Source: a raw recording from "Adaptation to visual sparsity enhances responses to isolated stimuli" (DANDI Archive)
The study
The authors use two-photon microscopy to image genetically targeted neurons of the motion-vision pathways in the optic lobe of living, head-fixed Drosophila viewing light and dark patterns. They ask whether these neurons adapt to stimulus sparsity, that is, whether contrast changes are rare and isolated or dense. The optic lobe is built of repeating columns; neighbouring columns serve neighbouring points of the visual field.

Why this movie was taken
It is one of many recordings across cell types and flies, not chosen for what it shows, and may be uneventful. Mi1 neurons (ON-pathway medulla cells) of a 2-7-day-old female express GCaMP6f (UASGC6f; R19F01), brighter when calcium rises. Top: fluorescence. Bottom: difference from each pixel's clip median (grey none, white brighter, black dimmer). One plane, first minute of 7 min; 4 raw frames averaged per frame, about 0.31 s apart at the stated 13 frames/s (the file also carries a conflicting rate of 3). Background was subtracted and the images smoothed; alignment jumps were undone in 27 raw frames. Remaining whole-image jumps are not neural activity; paired black and white edges may be tissue motion. Stimuli, their times and the scale are not recorded.

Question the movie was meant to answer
Does calcium in Mi1 neurons change during the recording, when, where, and together or separately across the tissue?

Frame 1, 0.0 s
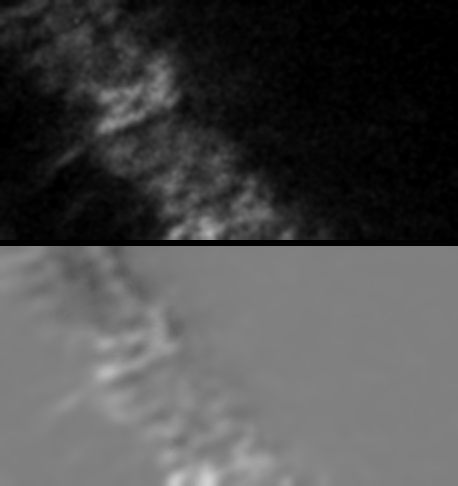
Mi1 neurons repeat once per column through the fly's medulla, each carrying brightness information from one point in visual space. From other work, L1 lamina cells hyperpolarise when light increases and so release less glutamate, which acts through chloride channels; Mi1 then depolarises, calcium enters, and its terminals in the deep medulla excite the dendrites of T4, the ON motion detectors. This sign inversion is shared among several synapses: Mi1 loses its ON response in flies lacking the glutamate-gated channel, but not when only Mi1 loses it, and GABA receptors contribute [PMC6845231]. Here GCaMP6f reports Mi1 calcium, and the experiment asks whether the response to a contrast change depends on how sparse such changes are.

The labelled Mi1 processes form an oblique band of neuropil, probably one medulla layer cut across many columns, with a thin neurite leaving one edge, plausibly an axon segment running along a column. Calcium signal is uneven: one cluster of streak-like processes mid-band, next to that neurite, and another group at the far end of the band, beyond the neurite, stand out from dimmer neighbours. Both are brighter than their clip median, which could mean columns active at the start. However, baseline brightness also varies with reporter level and how much arbor lies in the plane, and the band is slightly displaced. One frame cannot separate these, so activity remains unproven.

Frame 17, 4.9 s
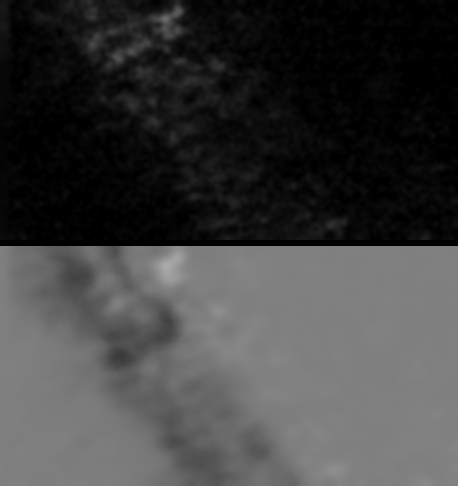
Calcium very probably falls across the whole Mi1 population, then jumps briefly and together. The mid-band cluster fades first, over about 1.5 s, while processes at the far end stay bright; by 2.5 s every group has fallen well below its starting level. Between 0.9 and 2.5 s the band stays in nearly the same plane, so motion cannot account for this decline. Within one step, from 3.4 to 3.7 s, cluster, middle, both ends and the thin neurite all brighten three- to five-fold, in a plane that closely matches the dim views before it. By 4.3 s the signal has halved again as the band begins to slide.

Another fly's Mi1 band, recorded in the same way and lying still, also dims over its first 3 to 4 s and jumps at 4.3 s. A shared visual sequence, first removing and then briefly supplying light, is the simplest explanation, although the stimulus is not recorded. Release of many Mi1 cells from glutamatergic inhibition would produce the jump.

From 4.6 s the brain moves: the band shifts by roughly half its width and its texture no longer matches, so a different arbor depth is in view. The streak pair at the cut end at 4.9 s may or may not be the mid-band cluster, and the dimness then cannot be read as calcium.

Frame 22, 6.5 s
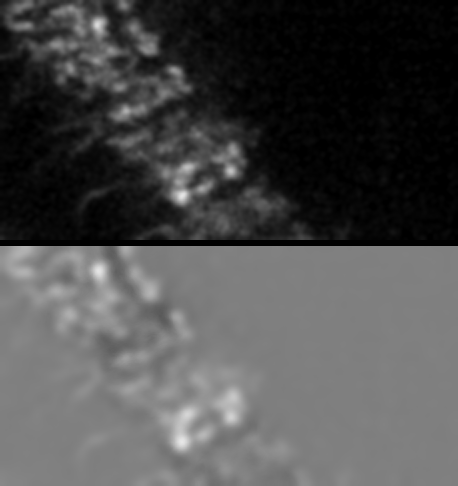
Separate groups of Mi1 columns now brighten one after another, the best evidence so far for column-specific calcium rises. The band is still dim and smeared until 5.5 s, then slides back toward its usual place by 5.8 s, so the first part of the recovery is largely tissue returning to the plane. From 5.8 to 6.2 s, however, one compact cluster of processes toward the far end of the band nearly doubles while the columns at the opposite, cut end remain below their clip median. By 6.5 s those columns have more than doubled too, while the first cluster barely changes and stays in position.

Uniform dimming or sideways motion cannot easily explain this staggered order. If neural, neighbouring visual points may have brightened at different times, with Mi1 released from glutamatergic inhibition column by column. But thin neurites also sharpen at 6.5 s, so a tilting band re-entering focus remains possible. The mid-band streaks stay near their median, so they do not share the first rise.

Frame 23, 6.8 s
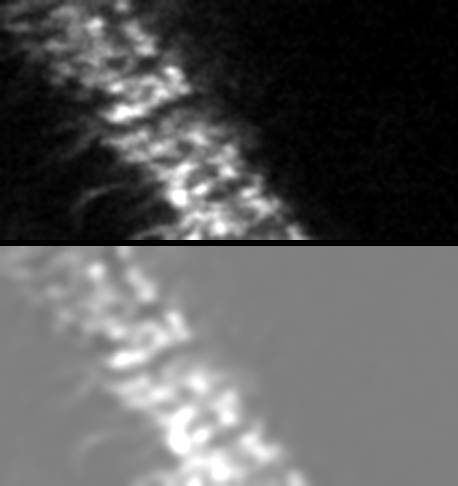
Calcium very probably rises in many Mi1 columns at once, spreading the activity beyond the compact cluster. Within about 0.3 s, the mid-band streaks and the columns between them and the cluster more than double, the faint haze past the cluster triples and becomes a distinct mesh, and both the near and outer parts of the cluster brighten by more than half. At the opposite end most processes brighten by about a third, while the outermost ones dim slightly. The thin neurites brighten by roughly half, as Mi1 axons carrying the same calcium signal could.

The same processes lie in nearly the same places before and after, so neither a sideways jump nor a large change of depth fits the rise. Another fly's Mi1 band, recorded in the same way, shows a matching peak at 7.4 s, 0.6 s later, just as its earlier jump trailed this fly's by 0.6 s. Two brains would not share motion, so a common visual event is the likely cause, probably a brightness increase over many visual points that eased inhibition of these Mi1 cells nearly together.

The order of brightening, cluster, cut end, then the columns between and beyond, does not fit a simple edge sweeping across the columns. A slight tilt could still exaggerate the rise at one end.

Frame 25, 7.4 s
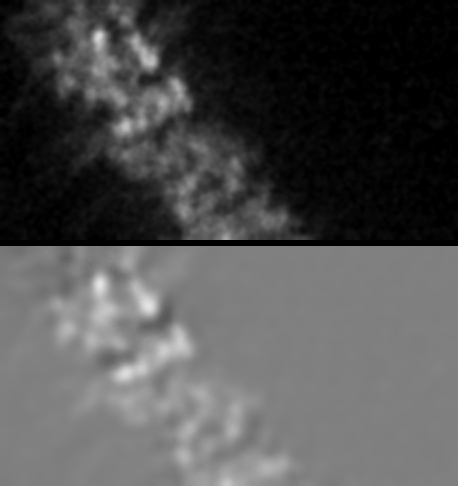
The bright state of the Mi1 columns does not last, so the calcium rise at 6.8 s was a transient. By 7.1 s nearly every process along the band has dimmed in place, by about a third to a half in most groups but by only a sixth at the far end. The mesh and its position still match the view at 6.8 s closely, so most of this loss is probably calcium, not focus. GCaMP6f could fall substantially in 0.3 s if L1 glutamate release resumed and inhibited many Mi1 cells together. The other fly's Mi1 signal also drops soon after its matching peak.

At 7.4 s the band splits. The columns at the cut end and the mid-band streaks partly rebrighten, while those nearer the thin neurites and beyond dim further and blur. Separate visual inputs could do this, but the tissue also slips along the band, leaving bright-dark pairs around the recovering columns, so a tilt is at least as likely.

Much of the band remains above its median, so some residual calcium elevation is possible.

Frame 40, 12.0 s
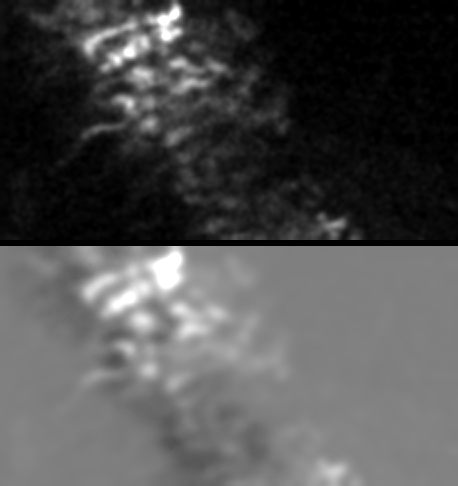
Calcium very probably rises in one compact group of Mi1 processes, the paired-streak cluster, while it falls in the columns farther along the band. Between 7.1 and 8.0 s the cluster almost doubles as the group beyond it and the far end both lose half their signal, with the same processes still in place; neither uniform refocusing nor dimming produces opposite changes. The balance shifts at 8.6 s, when the farther group nearly doubles and the cluster dims, and reverses strongly at 10.2 to 10.5 s, when the cluster becomes the brightest structure, over three times its neighbours. Light reaching a few visual points at a time, easing glutamatergic inhibition of only those Mi1 cells, could produce these local rises. Dense labelling alone cannot: the cluster was no brighter than the farther group at 6.5 s in a similar plane.

Motion interrupts the record at 8.9 to 9.5 s and again from 10.8 s, when the band takes on a texture that fits none of the earlier views. The streak pair near the cut end and the thin neurite visible at 9.5 s and from 10.8 to 12.0 s therefore belong to a different arbor depth, and may or may not be the same columns displaced. The spots between them are already present at 10.8 s, smear at 11.7 s and sharpen at 12.0 s, so their brightening is mainly refocusing.

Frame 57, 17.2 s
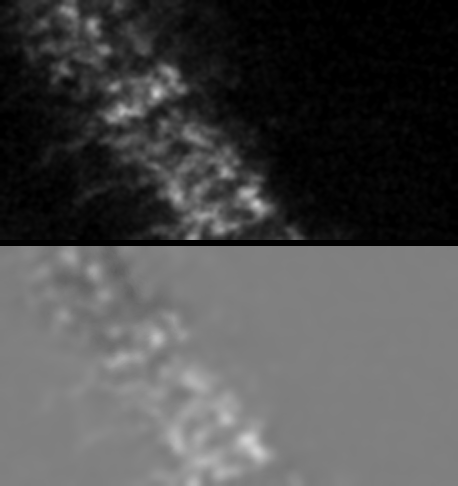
Mi1 columns probably shift calcium between groups by the end of this interval, although movement of the brain through the plane dominates the start. From 12.0 to 12.9 s the streaked group near the cut end stays bright while columns along one flank gain signal, but the view is still at a different arbor depth from the usual one. By 13.8 s the band has jumped back and the curved neurite is gone, and at 14.8 s processes smear together. The band dims and shifts again at 16.3 s.

The clearest change follows that return. From 16.6 to 17.2 s the columns at the far end double and the group beyond the paired-streak cluster gains more than half, while the cluster holds steady and then loses about a quarter. Comparing 15.4 with 17.2 s gives the same result, the cluster dimmer and the farther columns brighter, and there the thin neurites have almost the same brightness in both views, so focus is probably similar. Uniform dimming cannot produce opposite changes. Mi1 cells in the farther columns could have depolarised as glutamatergic inhibition eased, while the cluster's calcium fell. A slight tilt could still exaggerate the difference between the ends.

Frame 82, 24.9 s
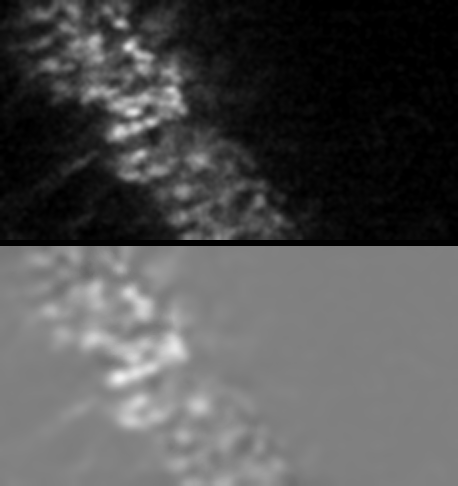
Calcium very probably rises across nearly the whole Mi1 band at 19.1 s, the main event here. The band returns from a brief displacement at 18.8 s with the paired-streak cluster, the columns between the groups, the farther group and the far end all a quarter to a half brighter than at 18.2 s. The same processes then dim in place, most losing about half their signal by 19.7 s, so this is a transient, not a change of depth. Another fly's Mi1 band peaks 0.6 s later and also falls by about half, which points to a shared visual event. A brightness increase over many visual points would ease glutamatergic inhibition of these Mi1 cells together, and its end would restore it.

The band becomes a faint haze at 20.9 s, mainly tissue motion, but at 21.8 s the cluster doubles and the cut-end columns gain half in place while the far end does not change; the other fly shows no peak then, so this may be local calcium. The band is displaced and smeared again at 22.5 s.

At 24.9 s the cluster and the cut-end columns brighten by half or more over 24.3 s, while the far columns hardly change. The band slides and the straight neurite sharpens, so focus contributes, but the other fly peaks again 0.6 s later, supporting a real rise about 6 s after the last.

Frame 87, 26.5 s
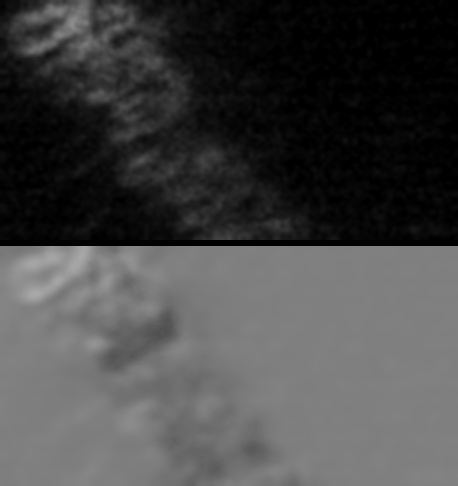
Mi1 calcium probably falls in most columns just after the rise at 24.9 s, before the brain moves out of the plane again. By 25.2 s the bright processes have smeared into haze and the straight neurite is faint. At 25.5 and 25.8 s the texture is sharp again and the same processes can be matched, yet the paired-streak cluster has recovered its streaked form with only a little over half of its brightness. The columns beyond it have also lost about half of theirs and lie slightly below their median, while the cut end keeps more. Sharpness returning without brightness is what a calcium decline predicts, and another fly's Mi1 band falls similarly after its own matching peak. Renewed glutamatergic inhibition could have lowered calcium in these cells together. A curved neurite now shows while the straight one is fainter, so a small tilt contributes.

By 26.5 s the cluster gives way to fine, dim streaks as the band slides, while looped processes at the band's cut end stay above median. This change in texture suggests a different arbor depth rather than cluster-specific silencing.

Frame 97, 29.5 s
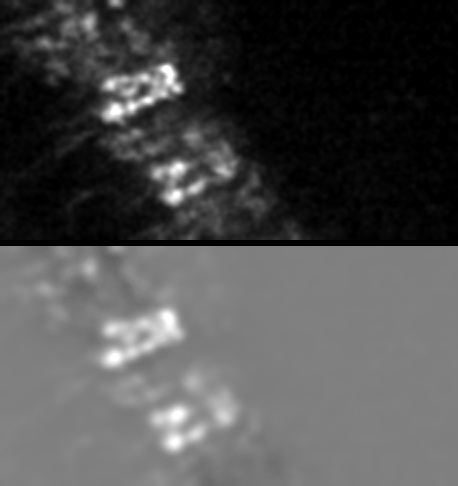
Calcium very probably rises in two separate groups of Mi1 columns while the columns between them change much less, strong evidence for local activity. At 27.4 and 29.5 s the band occupies nearly the same place and the same fine processes can be matched. The paired-streak cluster goes from slightly below its median to far above it, nearly tripling, and a second group farther along almost doubles. The processes between them rise by about half, and those at the cut end and the far end do not share the rise.

Mi1 cells in those columns may have depolarised as glutamatergic inhibition eased at separate visual points. The second group already stands out at 28.0 s while the cluster remains modest, suggesting different onsets, but the band then shifts and changes texture, so the later rise cannot be timed. Thin neurites brighten by 29.5 s, so a small depth change may contribute, although refocusing would not spare the ends. Another fly's Mi1 band shows no shared peak at this time, which also fits a response confined to a few visual points.

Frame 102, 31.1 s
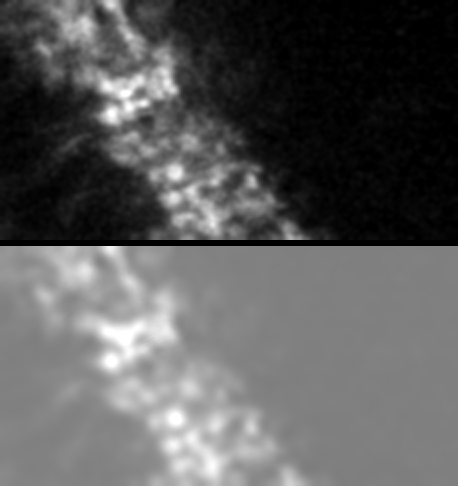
Mi1 calcium very probably shifts from two local groups of columns to nearly the whole band. Both groups stay bright and stable through 29.8 s. By 30.2 s the group farther along has faded by about a fifth while the paired-streak cluster is still gaining, so calcium probably fell there first. The band then slides at 30.5 s and leaves the plane at 30.8 s, which hides the decline and the onset of what follows.

At 31.1 s the band is back. Compared with 30.2 s, the cluster is no brighter, but the columns at the far end have more than doubled, those at the cut end have nearly doubled, and the formerly quiet columns between the groups have gained about a third. The straight neurite brightens by nearly half, less than either end. Refocusing alone would not leave the cluster unchanged. Another fly's Mi1 band peaks in the same way 0.6 s later, so a shared visual event, probably a widespread light increase that eased glutamatergic inhibition across many columns at once, is the likely cause. It comes about 6 s after the rise at 24.9 s, which had its own counterpart in that fly. Fine texture changes slightly, so some depth shift remains possible.

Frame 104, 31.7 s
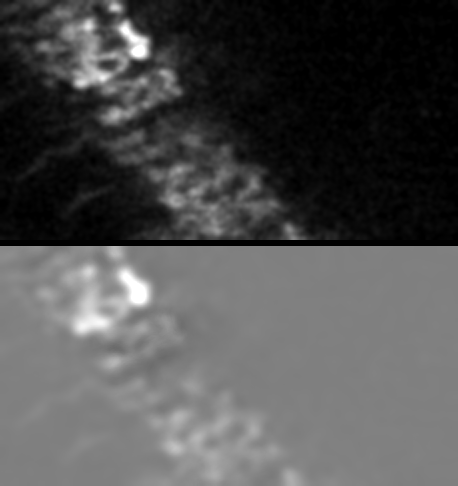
Mi1 calcium now probably falls across most of the band while it rebounds sharply in one local group of columns, a clear sign that columns change separately. From 31.1 to 31.4 s the paired-streak cluster and the columns just beyond it lose about a third of their signal but keep their positions and become more finely resolved, so blurring cannot explain the loss. By 31.7 s the cluster has less than half its brightness at 31.1 s and lies near its median. GCaMP6f can decay this quickly if renewed L1 glutamate release inhibits these Mi1 cells.

The exception lies next to the cluster, in the looped processes at the band's cut end. They dip with the rest at 31.4 s, then a two-lobed process at the outer edge, already recognisable, brightens by more than half and becomes the brightest structure at 31.7 s. Neighbouring visual points may have brightened as others darkened. The thin neurites change shape slightly, so a small depth shift could exaggerate the contrast. The orderly decline in place supports reading the 31.1 s rise as calcium.

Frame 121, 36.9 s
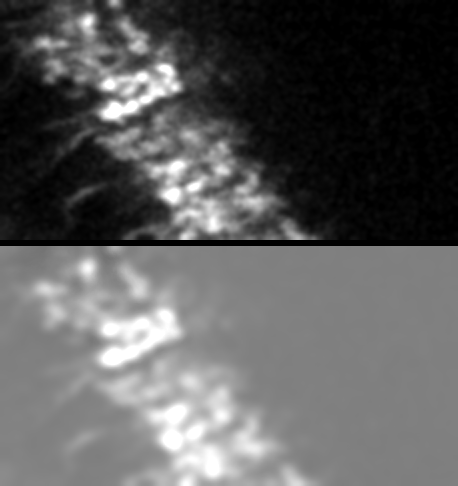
Mi1 calcium very probably rises first in the paired-streak cluster and then across nearly the whole band. In the middle of this interval smearing and altered texture mainly show brain movement, but 31.7 and 35.1 s match well: the two-lobed process that dominated at the cut end is still recognisable but much dimmer, which supports a brief local rise there and not dense labelling.

After the plane shift at 36.0 s the band stays in place, so the order can be read. At 36.3 s the cluster is already half as bright again as at 35.1 s, while the group beyond it is dim. At 36.6 s the far group and the far end begin to brighten. Within the last 0.3 s the middle columns more than double, the farther group nearly doubles, the far end gains half, and cluster and cut end rise by a quarter to a third. The thin neurites more than double, as axons sharing the calcium signal could.

Detail was already sharp at 36.3 s, so better focus explains little. Another fly's Mi1 band peaks 0.6 s later with nearly the same size, and this broad rise comes about 6 s after the one at 31.1 s. A shared, repeating visual event that eases glutamatergic inhibition over many columns is the likely cause, with the cluster's earlier rise a local response.

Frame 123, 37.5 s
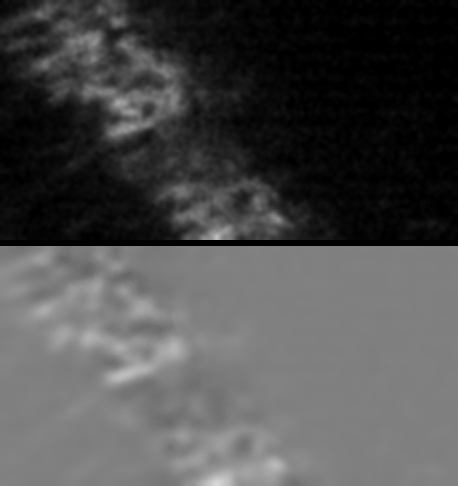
Mi1 calcium probably begins to fall at once after the broad rise, but the brain's movement soon hides its course. At 37.2 s spots along the band are stretched and the neurites nearly vanish into haze; rapid tissue motion spreads the paired-streak cluster's signal and lowers its peaks. Spreading does not remove light, however, and the signal summed over the whole band has dropped by about a sixth, with the cluster, the middle columns and both far groups each down by a quarter to a third. Renewed glutamatergic inhibition would explain this, and another fly's Mi1 band halves soon after its own matching peak. The cut end does not share the loss, which could mean calcium held up there, or only that this end moved less out of focus.

By 37.5 s fine detail returns, yet the band has slid along itself and the cluster is a dim mesh with dark gaps, probably a different arbor depth. Calcium has probably fallen further, since sharpness recovers without the former brightness. The columns between the two groups become featureless haze, suggesting they have left focus, so no size can be given to their change.

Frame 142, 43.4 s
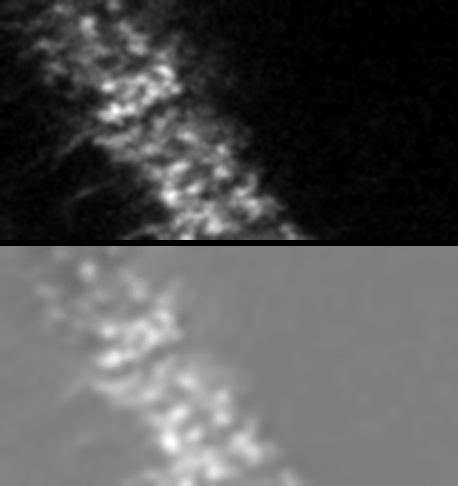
Calcium very probably rises and falls separately in different Mi1 columns here, then rises in many together. The band is displaced from 39.4 to 40.0 s and slides briefly at 41.2 and 42.2 s, but at 38.5, 41.5, 42.5 and 43.4 s it lies in nearly the same plane, and the same processes and neurites can be matched. At 38.5 s the group beyond the paired-streak cluster is brightest while the cluster is modest. By 41.5 s the balance has reversed: that group has dimmed from a peak at 38.8 s and the cluster has nearly doubled, with little change in shape. At 42.5 s both are dimmer, while processes on the cluster's cut-end side brighten. Light increases at different visual points could release these Mi1 cells from glutamatergic inhibition at different times.

By 43.4 s the cluster rebrightens and the columns beyond it, including those previously quiet, rise together, the farther groups about doubling; the cut-end processes fall slightly. The neurites also double, which either their own calcium or better focus could cause. Another fly's Mi1 band peaks 0.9 s later, and this rise follows the one at 36.9 s by about 6 s, so it probably belongs to the same repeating, shared visual event.

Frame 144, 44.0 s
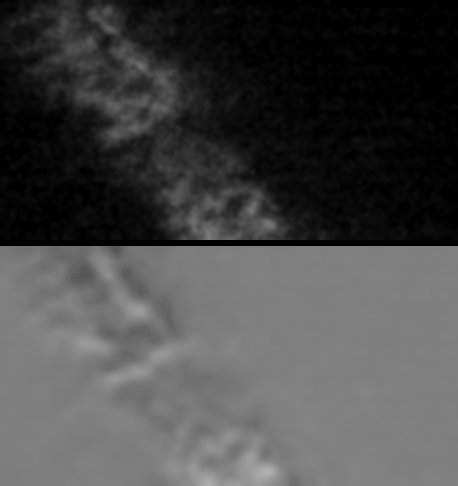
The broad bright state of the Mi1 columns lasts well under a second, and its end begins as a calcium fall before the brain leaves the focal plane. By 43.7 s the band still matches the previous view closely, yet the paired-streak cluster and the columns between the groups have each lost about a third of their signal, the group farther along about a fifth, and the columns at the far end almost none. Renewed glutamatergic inhibition reaching different visual points unequally could produce this; loss of focus alone would be expected to dim both ends. The thin neurites lose half their signal and spots soften, so part of the plane was probably slipping away as well. Another fly's Mi1 band also halves after its matching peak, which supports a real decline.

By 44.0 s the neurites are gone, the cluster has become a displaced mesh with dark gaps, and the middle columns lack detail. That is mainly a different arbor depth, so calcium cannot be followed across this step.

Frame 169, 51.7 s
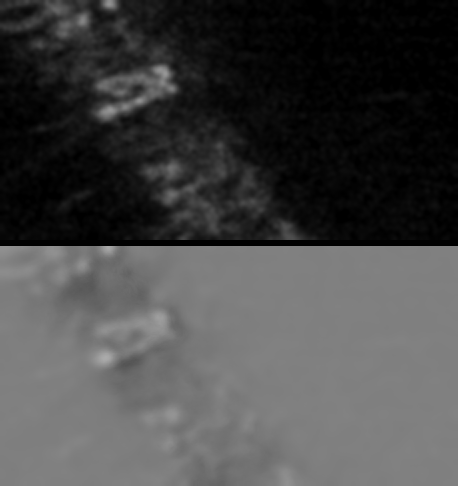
Mi1 calcium very probably rises and falls across nearly the whole band between 48.9 and 50.5 s, in a staggered order. At 49.2 s the far end doubles and the group beyond the paired-streak cluster and the middle columns gain about a third to a half, although the view is slightly smeared. By 49.5 s those columns have fallen by about a third while the cut-end columns rise by more than half and its two-lobed process becomes very bright, as the cluster peaks. By 50.5 s all but the cut end lie far below their median. Opposite changes at the two ends do not fit shared refocusing, and another fly's Mi1 band peaks within the same half second it trailed at earlier events, about 6 s after its last. A brightness increase reaching different visual points at slightly different times is a likely cause, though a tilt could exaggerate the stagger.

Local changes flank it. From 45.2 to 46.5 s the cluster doubles from below its median while the group farther along hardly changes. By 51.7 s the cluster has more than doubled from its low at 50.5 s, while the columns just beside it on the cut-end side drop below median and those beyond stay mostly dim. Local easing of glutamatergic inhibition would explain these, and the repeated dimming argues against dense labelling. Motion blurs the band at 48.0 and 51.1 s.

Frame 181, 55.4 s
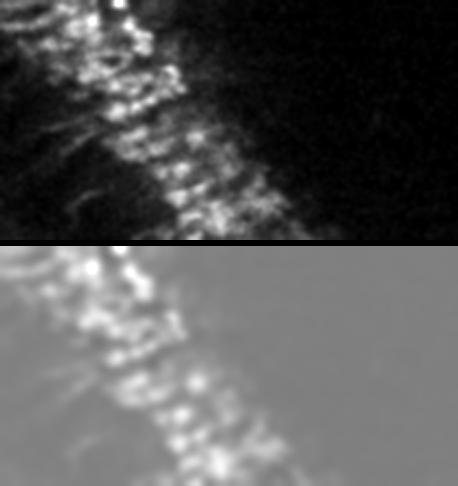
Mi1 calcium very probably moves from the paired-streak cluster to the columns farther along, then rises across nearly the whole band. The fairest comparison is 51.7, 54.2 and 55.4 s, when the cluster's streaks and the spots farther along can be matched; in between, smearing and altered texture mainly show brain movement. By 54.2 s the cluster is recognisable and slightly dimmer while the farther group has more than doubled, a change that uniform refocusing cannot produce. Neighbouring visual points may have changed brightness differently.

By 55.4 s the cluster and the usually quiet columns between the groups have about doubled over 54.2 s, the cut-end processes have nearly doubled, and the farther group, already bright, gains little. A light increase spanning many visual points could have eased glutamatergic inhibition of these Mi1 cells nearly together, as I proposed at 31.1 and 43.4 s. Another fly's Mi1 band peaks 0.6 s later, and the rise comes about 6 s after the one at 49.2 s, so a shared, repeating visual event is the likely cause. The thin neurites also triple and the band is displaced at 54.8 s, so better focus may add to the rise and its onset cannot be timed.

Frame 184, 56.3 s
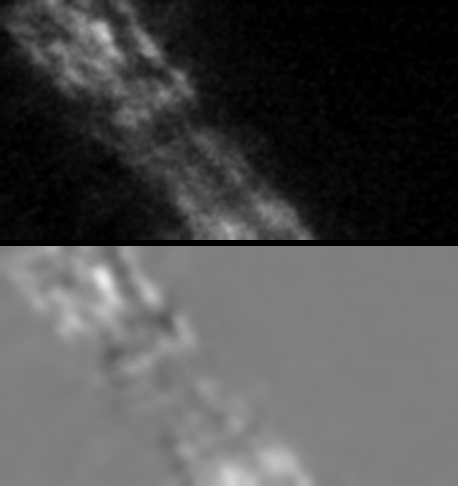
Mi1 calcium very probably falls at the cut end while it rises in the columns farthest along the band, then falls almost everywhere. From 55.4 to 55.7 s the same processes and thin neurites stay in place. The cut-end processes dim clearly and the paired-streak cluster modestly, yet the far group becomes the brightest structure. Focus shared across the plane cannot produce these opposite changes, although a small tilt could add to them. Light may have reached the far group's visual points later, releasing those Mi1 cells from glutamatergic inhibition as it returned elsewhere; a moving edge is possible, but one handover cannot show it.

By 56.0 s the far group has lost most of its gain and the rest is dimmer, with the mesh still recognisable. Renewed inhibition would explain this, though the neurites fade too. This decline in place supports real calcium in the 55.4 s rise. At 56.3 s everything smears along the band and the neurites vanish, so that last step is mainly brain movement.

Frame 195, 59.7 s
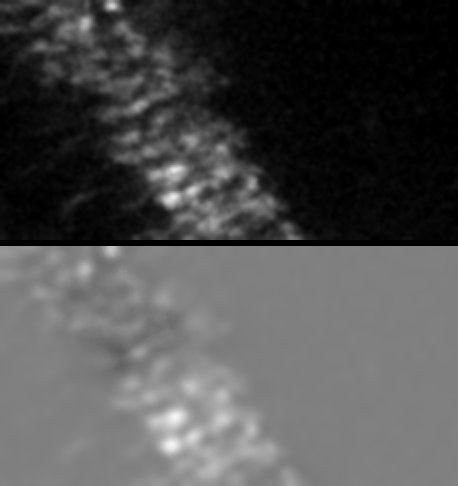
Mi1 calcium very probably falls in the columns at the end away from the curved neurite, while it rises or stays high in the columns beside that neurite and spreads into the middle. The fairest comparison is 57.5 with 59.7 s, when the same streaks return to nearly the same place. At 57.5 s both end groups are bright around a quieter middle. By 58.2 s, with the band still in place, the cut end has lost about a third of its signal while the columns at the far end have gained half. By 59.7 s the two-lobed spot at the cut end no longer stands out, yet the streaks beside the neurite are brighter and middle columns have become distinct. Glutamatergic inhibition may have returned at some visual points as it eased at others, though a small tilt could contribute.

The changes between these views are mainly brain motion: smearing at 56.3 and 58.5 s is followed by similar dim, altered textures at 56.9 and 59.1 s. These two cycles, about 2.2 s apart, continue a repeating slide and loss of plane that has recurred roughly every 1.5 to 2.2 s, with a few longer gaps, over the last half-minute. Such rhythmic movement is probably muscle-driven, and it makes comparisons at matched phases the more trustworthy ones.

